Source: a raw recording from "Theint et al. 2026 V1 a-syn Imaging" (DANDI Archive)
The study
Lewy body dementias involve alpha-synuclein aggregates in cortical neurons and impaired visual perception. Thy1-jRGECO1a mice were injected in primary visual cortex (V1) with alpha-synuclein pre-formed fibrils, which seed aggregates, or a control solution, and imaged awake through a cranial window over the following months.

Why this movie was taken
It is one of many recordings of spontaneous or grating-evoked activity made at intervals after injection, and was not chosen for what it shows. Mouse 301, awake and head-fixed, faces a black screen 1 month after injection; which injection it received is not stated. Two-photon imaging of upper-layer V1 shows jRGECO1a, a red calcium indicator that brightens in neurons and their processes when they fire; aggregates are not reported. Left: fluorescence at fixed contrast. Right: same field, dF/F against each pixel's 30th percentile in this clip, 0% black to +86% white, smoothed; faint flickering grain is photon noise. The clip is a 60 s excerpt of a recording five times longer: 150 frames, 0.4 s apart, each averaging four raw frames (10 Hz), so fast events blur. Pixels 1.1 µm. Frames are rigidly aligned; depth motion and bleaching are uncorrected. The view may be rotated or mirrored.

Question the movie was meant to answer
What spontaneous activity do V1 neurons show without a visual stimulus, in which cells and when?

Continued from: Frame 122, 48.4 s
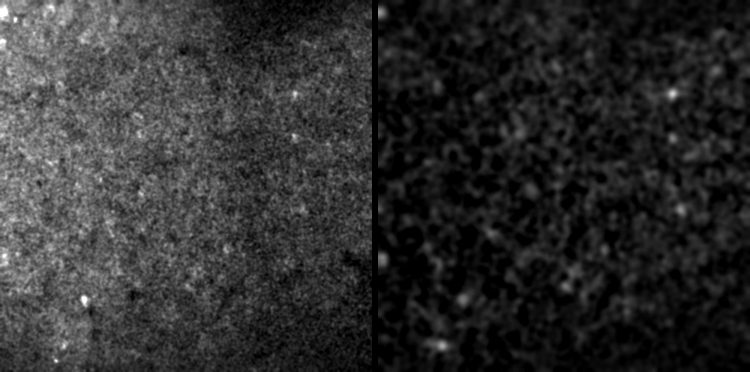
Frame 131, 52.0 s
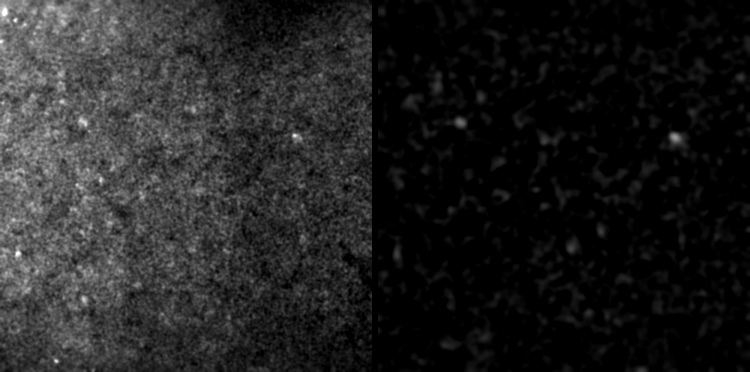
The network fires another strong burst, then settles into weak, staggered firing. The soma already raised at 48.4 s reaches the top of the dF/F scale at 48.8 s while the neuropil stays bright, about 8% above baseline, then is near baseline by 49.6 s as the neuropil returns to its baseline too. Shared synaptic drive may have waned, leaving calcium to clear.

Local handoffs follow. In the lower corner, one cell fades after 48.4 s while a neighbour appears at 48.8 s and lingers faintly to 50.4 s. Elsewhere, a soma raised at 50.8 s dims as an adjacent one strengthens at 51.2 s. Because both members of each pair keep their positions, separate spiking fits better than sideways drift, perhaps under shared local input.

The neuropil brightens again at 50.8 s with only modest somatic activity. By 52.0 s two separated somata stand out, one at a position weakly active at 48.4 s. The lower punctum is now much dimmer, so a depth shift probably exaggerates the surrounding quiet.

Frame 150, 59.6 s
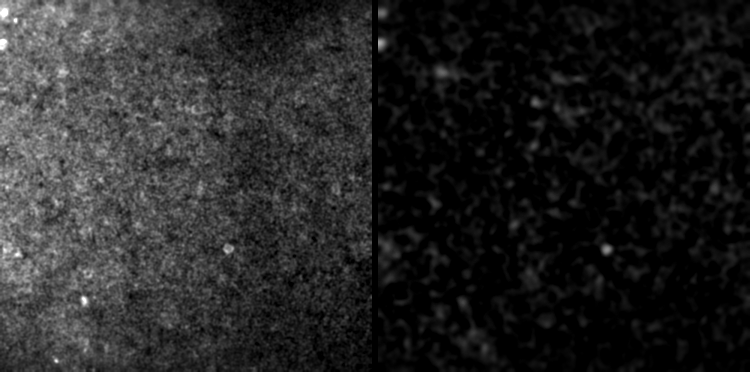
The network ends with sparse firing that passes between individual neurons and no field-wide synchrony, quieter than earlier in the clip. At 52.4 s four scattered somata are briefly raised, one of them carried over from 52.0 s; all have faded by 53.2 s, when a different ring-shaped neuron is weakly raised. It sits where the dominant burster of 28.8-30.0 s was, so that cell is still firing occasionally. At 54.0 s two more somata flare together, one of them strongly, and by 54.4 s a single weak soma remains in dark neuropil. Two neighbouring somata rise together at 57.2 s, and several scattered ones, including a lower ring-shaped neuron, are raised at 58.4 s. By 59.6 s these have faded and another ring-shaped soma dominates, probably after a short burst.

The neuropil stays within a few percent of baseline, slightly raised at 55.6 and 58.4 s, with single-frame drops of 6-7% at 54.4 and 56.8 s, the second its darkest moment. These drops reach every part of the field, even a dark, probably vessel-shadowed patch, so depth motion probably dominates them. An edge signal reaches the top of the dF/F scale at 58.0-58.4 s; lying at the border beside a steady bright punctum, it may reflect motion rather than firing.

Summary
In upper-layer V1, pyramidal neurons spike, admit calcium and brighten jRGECO1a; the signal then decays as pumps and exchangers clear it, by half in 0.1-0.2 s in Thy1-jRGECO1a mice (PMC6181368). Without visual patterns, recurrent input, thalamic drive and arousal probably set the firing. Here the network fired sparsely throughout, with activity passing among scattered neurons. The widest coactivation came at 8.8-10.8 s, on the largest neuropil rise of the clip, about 13% from 8.0 s; smaller groups formed near 20, 37 and 42 s. Onsets were staggered and many cells stayed dark. Single somata sometimes dominated: one from 11.6 to 16.4 s with a dip near 13.2 s, probably bursting, and another at 28.8-30.0 s, whose calcium built up in steps. Many paused and returned at the same positions: the second of these also fired at 17.2-18.8, 21.6 and 41.2 s, and one distant neuron burst at both 31.2 and 41.6 s. Lulls came near 14.4, 34.0, 38.8 and 52.0 s, and the last 12 s were the quietest. Most somatic falls fit calcium clearance, but sudden whole-field dimming at 14.4, 34.0, 54.4 and 56.8 s points to depth motion as well.

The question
The movie answers it partly. Spontaneous activity is sparse, distributed and mostly asynchronous. Scattered somata fire brief events or occasional sustained bursts, as at 29.2 s, and about half of the roughly 100 active sites were raised more than once. Coactivity is nonetheless higher and more variable than the same cells would give if they fired independently: up to ten sites together at 9.6 s, against a typical maximum of eight after shuffling their timing. It never becomes field-wide. Somatic activity rises and falls with the neuropil (correlation about 0.5), which suggests shared drive, though depth motion may add to this. Ring-shaped somata with indicator-poor nuclei are neurons, probably pyramidal given the promoter. Exact timing, spike counts and the fraction of active cells remain uncertain: 0.4 s sampling blurs onsets, the display saturates, and depth motion can hide or reveal cells. One minute from one mouse with unknown injection cannot show any effect of alpha-synuclein.

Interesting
1. The same neurons return repeatedly, but fixed partnerships are not established. Members of the lower corner group overlap at 10.0-10.8 s; later one fires at 28.8-29.2 s and a neighbour at 30.0-30.4 s, one after the other rather than together. Some pairs correlate weakly above shuffle (up to about 0.3 among the three main cells), largely through the first episode. Confidence in an ensemble is low. Test pairwise correlations over the full recording, after motion correction and neuropil subtraction.

2. Neuropil rises can accompany or slightly precede somatic recruitment (8.0 and 41.6 s) or occur with little of it (28.4-29.2, 39.6-40.0 and 48.4-48.8 s), perhaps synaptic input that stays subthreshold in most cells. V1 neuropil is known to fluctuate coherently over at least 200 µm, with individual somata following weakly (PMC5519560). Confidence is moderate that the signal rises, low about the cause, since movement could both shift the tissue and raise arousal. Test with simultaneous glutamate-sensor imaging and a calcium-independent structural label to track depth.

3. Lulls recur with dark neuropil (14.4, 34.0 and 38.8 s). They could mark arousal shifts or withdrawal of shared drive, or movement displacing the brain; the single-frame, whole-field drops favour movement at 14.4 and 34.0 s, while the slower decline to 38.8 s looks more neural. Test with pupil and running measurements, volumetric imaging, and electrophysiology, which is insensitive to optical focus.

